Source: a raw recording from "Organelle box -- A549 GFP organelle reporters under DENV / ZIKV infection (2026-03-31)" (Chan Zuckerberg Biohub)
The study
Live human A549 lung adenocarcinoma cells, each well carrying one GFP-tagged organelle marker, were imaged in 3D every 6 hours on a spinning-disk confocal, either uninfected or infected with Dengue or Zika virus. The collection lets organelles and cell form be compared across these conditions.

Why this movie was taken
It is one of nine fields from the Zika well D5 with the CLTA marker; companion fields show Dengue (C5) and uninfected (A5, B5) wells. Fields of one well may overlap and are not independent replicates. Left panel: GFP-tagged CLTA, marking clathrin-coated vesicles, as a maximum projection that may not span the whole cell depth (gamma 0.7, fixed contrast, brightest parts can saturate). Right panel: the same field in label-free phase, one plane. Scale 0.352 µm per pixel. Only 4 frames, at 0, 6, 12 and 18 h after the first frame; filming began a few hours after virus was added, and no dose is given. No channel reports which cells are infected. Cells can move, divide or detach unseen between frames. Bleaching, drift and focus are uncorrected. The field was not chosen for what it shows and may be uneventful.

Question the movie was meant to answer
Do the distribution and brightness of the CLTA signal, and the shape, number and arrangement of the cells, change over 18 h in a Zika-exposed well, and if so how?

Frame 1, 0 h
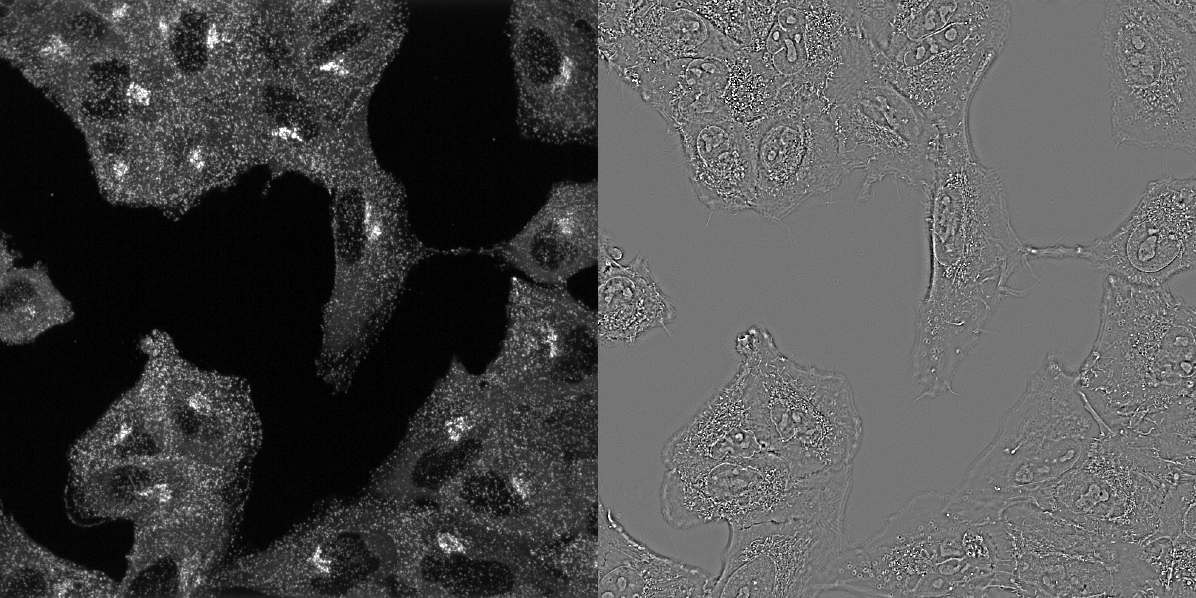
These A549 cells are running clathrin traffic at two main sites. CLTA is a light chain of the clathrin triskelion, which assembles with adaptors into coats that pinch off vesicles. The fine puncta scattered over every cell are probably mostly plasma-membrane pits and vesicles, with some endosomal coats. The dense cluster beside most nuclei fits coats on the trans-Golgi network and nearby recycling endosomes. A fainter haze is probably unassembled clathrin in the cytosol. Nuclei exclude the marker, and the dots across them probably sit on membrane above or below, collapsed by the projection.

In other work, Zika enters largely by clathrin-mediated endocytosis, replicates on remodelled ER and leaves through the Golgi. Filming began hours after virus was added, so much of the first entry has probably passed; the movie instead tests whether later infection disturbs coats, the Golgi region or cell form.

For now the cells look healthy: flat, attached, with intact nuclei and nucleoli, gathered in islands with open substrate between them. One elongated cell reaches into a gap and keeps a thin, CLTA-dotted strand to a neighbour, perhaps a retraction fibre or a remnant of division. No cell is rounded up or obviously dying, but that cannot show which are infected.

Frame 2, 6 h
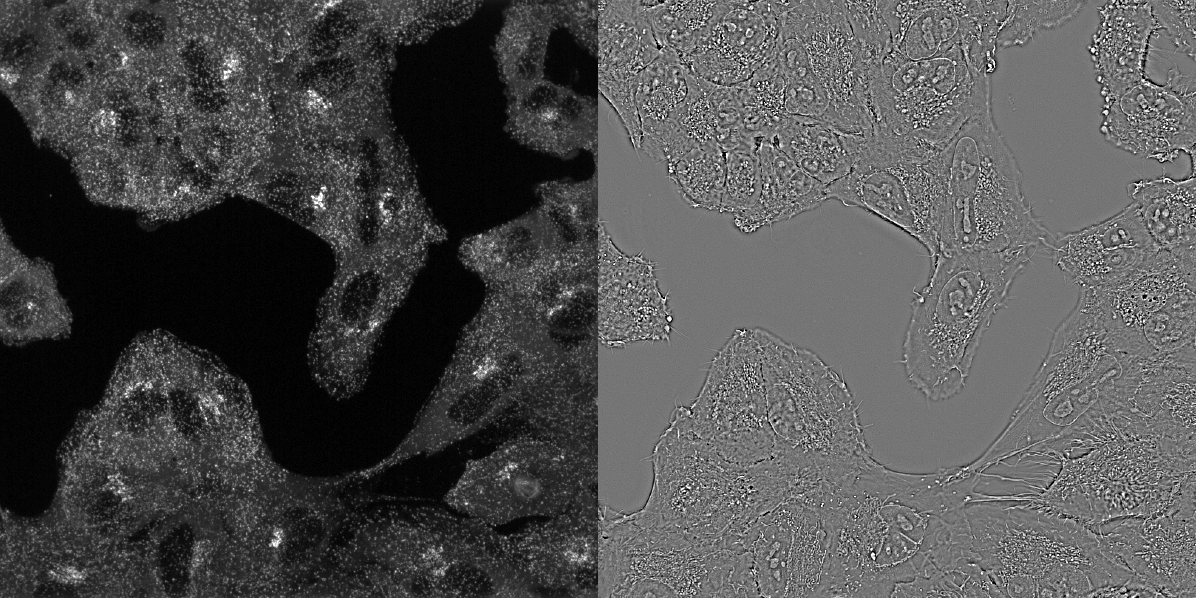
The cells are moving, rearranging and dividing, with no clear sign of virus-induced damage. Lower islands that had been separated now join along a smooth concave edge, probably held taut by actomyosin. Just inside it, one cell is very probably in mitosis: its nuclear outline and nucleoli have gone, its organelles radiate from the middle, and CLTA forms a fibrous, spindle-shaped haze there. In other work, GFP-tagged CLTA binds the mitotic spindle (PMC7875487). The strand-crossed wedge beside it is therefore best read as this cell drawing in to divide, leaving retraction fibres on the substrate, rather than neighbours being pulled apart.

The CLTA-dotted strand has gone, and the cells facing each other there are now separated by only a narrow gap. The tongue of cytoplasm reaching into the open space holds two nuclei in line, so its cell either divided unseen or was joined by another. The upper island also looks more crowded, which growth or migration could explain.

Elsewhere clathrin organisation persists: puncta still cover the cells and most juxtanuclear clusters remain compact, though dimmer, possibly from bleaching or focus. In the upper tongue cell, the cluster curls around a round clear area. A vacuole, a membrane fold or viral remodelling could produce it, and one cell cannot decide between them.

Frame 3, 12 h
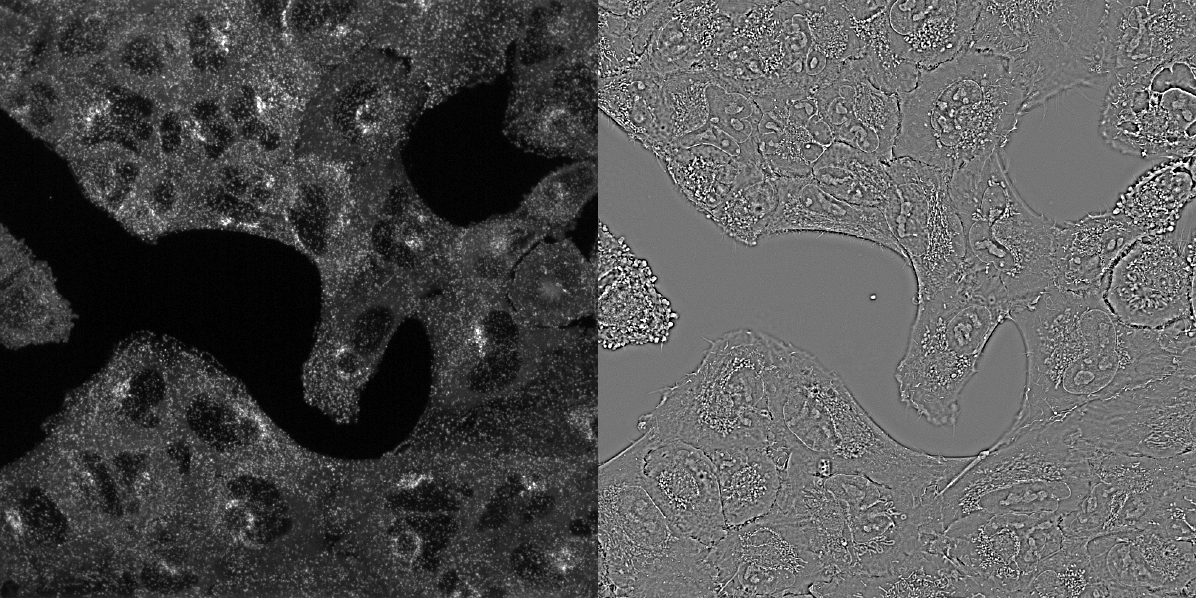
The islands are joining into a more continuous sheet while cells go on dividing; cells now cover about 82% of the field, against 73% at 6 h. Cells on the two sides of the narrow gap now touch, leaving a small pocket of bare substrate beside the tongue. The strand-crossed wedge below has filled and its CLTA spindle has gone, as expected if that cell completed division and spread back. A rounder cell at the right with a sharp phase border is probably another division: it shows no nuclear outline, its organelles are arranged radially, and CLTA forms a diffuse star-like glow at its centre.

In other cells a new pattern is emerging. The lower tongue cell's CLTA cluster, a loose band beside the nucleus at 6 h, now encircles a round, CLTA-poor area 6–8 µm across, and similar rings or arcs appear in an upper cell and in lower ones, some pressed into an indented nucleus with granular organelles crowded around the clear core. In other work, Zika gathers the ER into a compact, often ring-shaped factory beside a bean-shaped nucleus, with the centrosome and Golgi close by (PMC8699624). These rings could reflect such remodelling, more plausibly than at 6 h, but vacuoles or ordinary Golgi curvature remain possible, and no channel marks virus. Puncta persist, suggesting coats still assemble.

The isolated left cell looks coarsely granular, which could be early stress, or a cell thickening or partly detaching.

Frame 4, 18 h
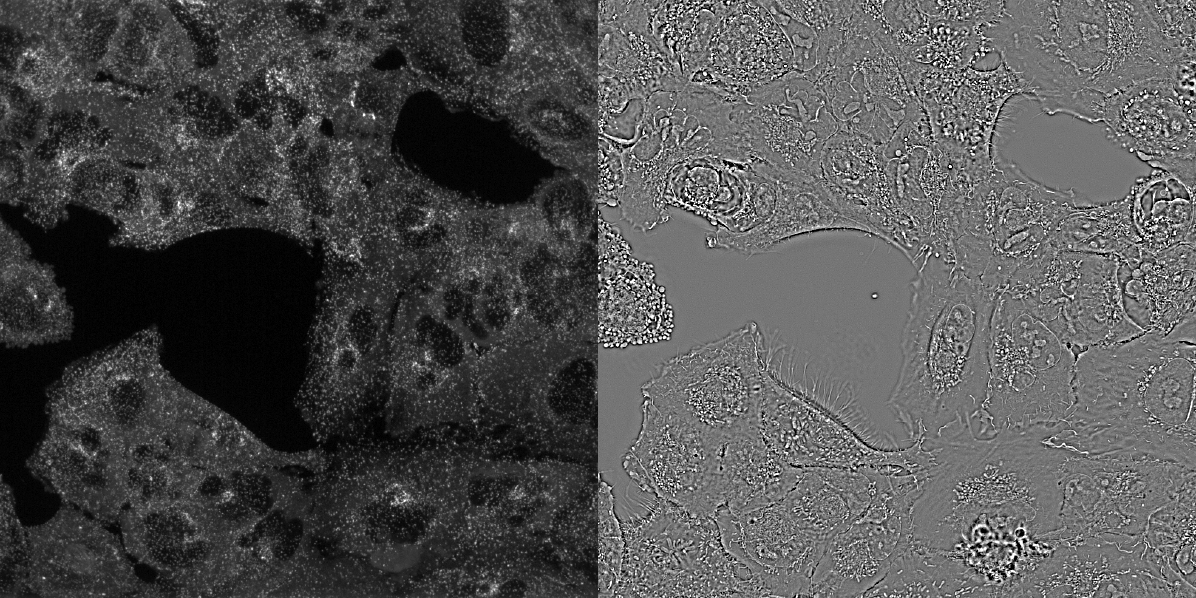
The sheet is closing some gaps while pulling back elsewhere. The lower tongue cell has spread against its neighbours, filling the pocket beside it, though a boundary still separates them; the opening above has narrowed from about 1,600 to 1,200 µm². The lower island instead has drawn in: bare substrate is exposed low on its left flank, and its edge facing the central opening has withdrawn roughly 10 µm, leaving fine hairs, probably retraction fibres still anchored at old adhesions as actomyosin pulls the margin back. At the island's lower left, a cell with radially arranged organelles, no clear nuclear outline and a faint CLTA haze may be dividing.

Clathrin puncta remain dense, so coats probably still form, but juxtanuclear clusters look looser or fainter, through Golgi scattering, bleaching or focus. The lower tongue cell keeps its CLTA-poor hole beside the nucleus, and rings or arcs are also visible in a cell near the upper left margin and others in the upper sheet. Viral factories displacing the Golgi therefore remain possible, but unproven.

A coarse, refractile clump now sits where one of the clearest ringed cells lay at 12 h, and CLTA there is partly a smooth, puncta-free haze. That cell has probably died, though drifting debris or a neighbour's corpse would look similar. The granular isolated cell stays attached. No channel shows whether Zika caused this death.

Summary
These A549 cells sort cargo through clathrin coats: scattered CLTA puncta are probably mostly surface pits and endosomal coats, while juxtanuclear clusters fit coats around the trans-Golgi and recycling endosomes. At 0 h the cells form separate, flat islands with compact, bright clusters. By 6 h the lower islands have joined along a taut concave margin, and one cell beside it is very probably in mitosis, with CLTA on its spindle and retraction fibres around it. By 12 h the upper and lower groups touch, that cell's wedge has filled, another cell at the right appears to be dividing, and several cells show CLTA arcs or rings around clear areas. By 18 h the lower tongue cell has spread against its neighbours, while the lower island has pulled back about 10 µm along one edge, leaving fine fibres. Clusters are looser and fainter, some rings persist, and puncta remain widespread, so coats probably still assemble. Migration, spreading and proliferation dominate; a refractile clump where a ringed cell had been is the main sign of death.

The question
Partly answered. CLTA does change: the cell area occupied by bright clusters falls from about 5.7% to 1.9% over 18 h, while puncta density falls by less than a tenth. Clusters also dim in three uninfected fields, so bleaching, focus or crowding probably explains much of this. The brightest CLTA falls somewhat further in three Zika fields (36–39%) than in those controls (26–30%), and late uninfected clusters look more compact, but the Zika fields share one well, so this is only a lead. Cell cover rises from 63% to 86% of the field; it also rises in the uninfected fields, and division probably contributes here, though cells entering the field could too. Gaps both close and reopen. Most cells remain attached, without widespread death. None of these changes can be assigned to Zika, because infected cells are not identified.

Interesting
1. CLTA rings around clear areas 6–8 µm across appear in one cell at 6 h and several at 12 h, and some persist at 18 h. In other work, Zika builds ring-shaped ER factories beside bean-shaped nuclei (PMC8699624); vacuoles or Golgi curvature could look similar. No equally clear ring stood out in the uninfected fields compared, but they were not counted blind, and indented nuclei occur there too. Low confidence in a viral cause; co-stain for Golgi, ER, lysosomes and Zika NS3 or double-stranded RNA, and score rings blind.

2. CLTA leaves its usual sites for a spindle-like structure in a cell at 6 h and a star-like glow in a rounder cell at 12 h, with a fainter candidate at 18 h. In other work, clathrin sits on the spindle and moving it away prolongs mitosis (PMC7875487). High confidence for the 6 h cell, moderate at 12 h, low at 18 h; add a DNA marker and faster imaging to test whether infection changes division.

3. A refractile clump with a smooth CLTA haze at 18 h lies where a ringed cell was at 12 h, and cells at the upper edge and right gain sharply refractile, nested outlines. Similar shrivelled clumps appear in another Zika field. Moderate confidence that the clump is a dying cell, low that the nested cells are stressed, vacuolated or engulfed, and low in any viral cause; use death and membrane markers, z-stacks and faster imaging.

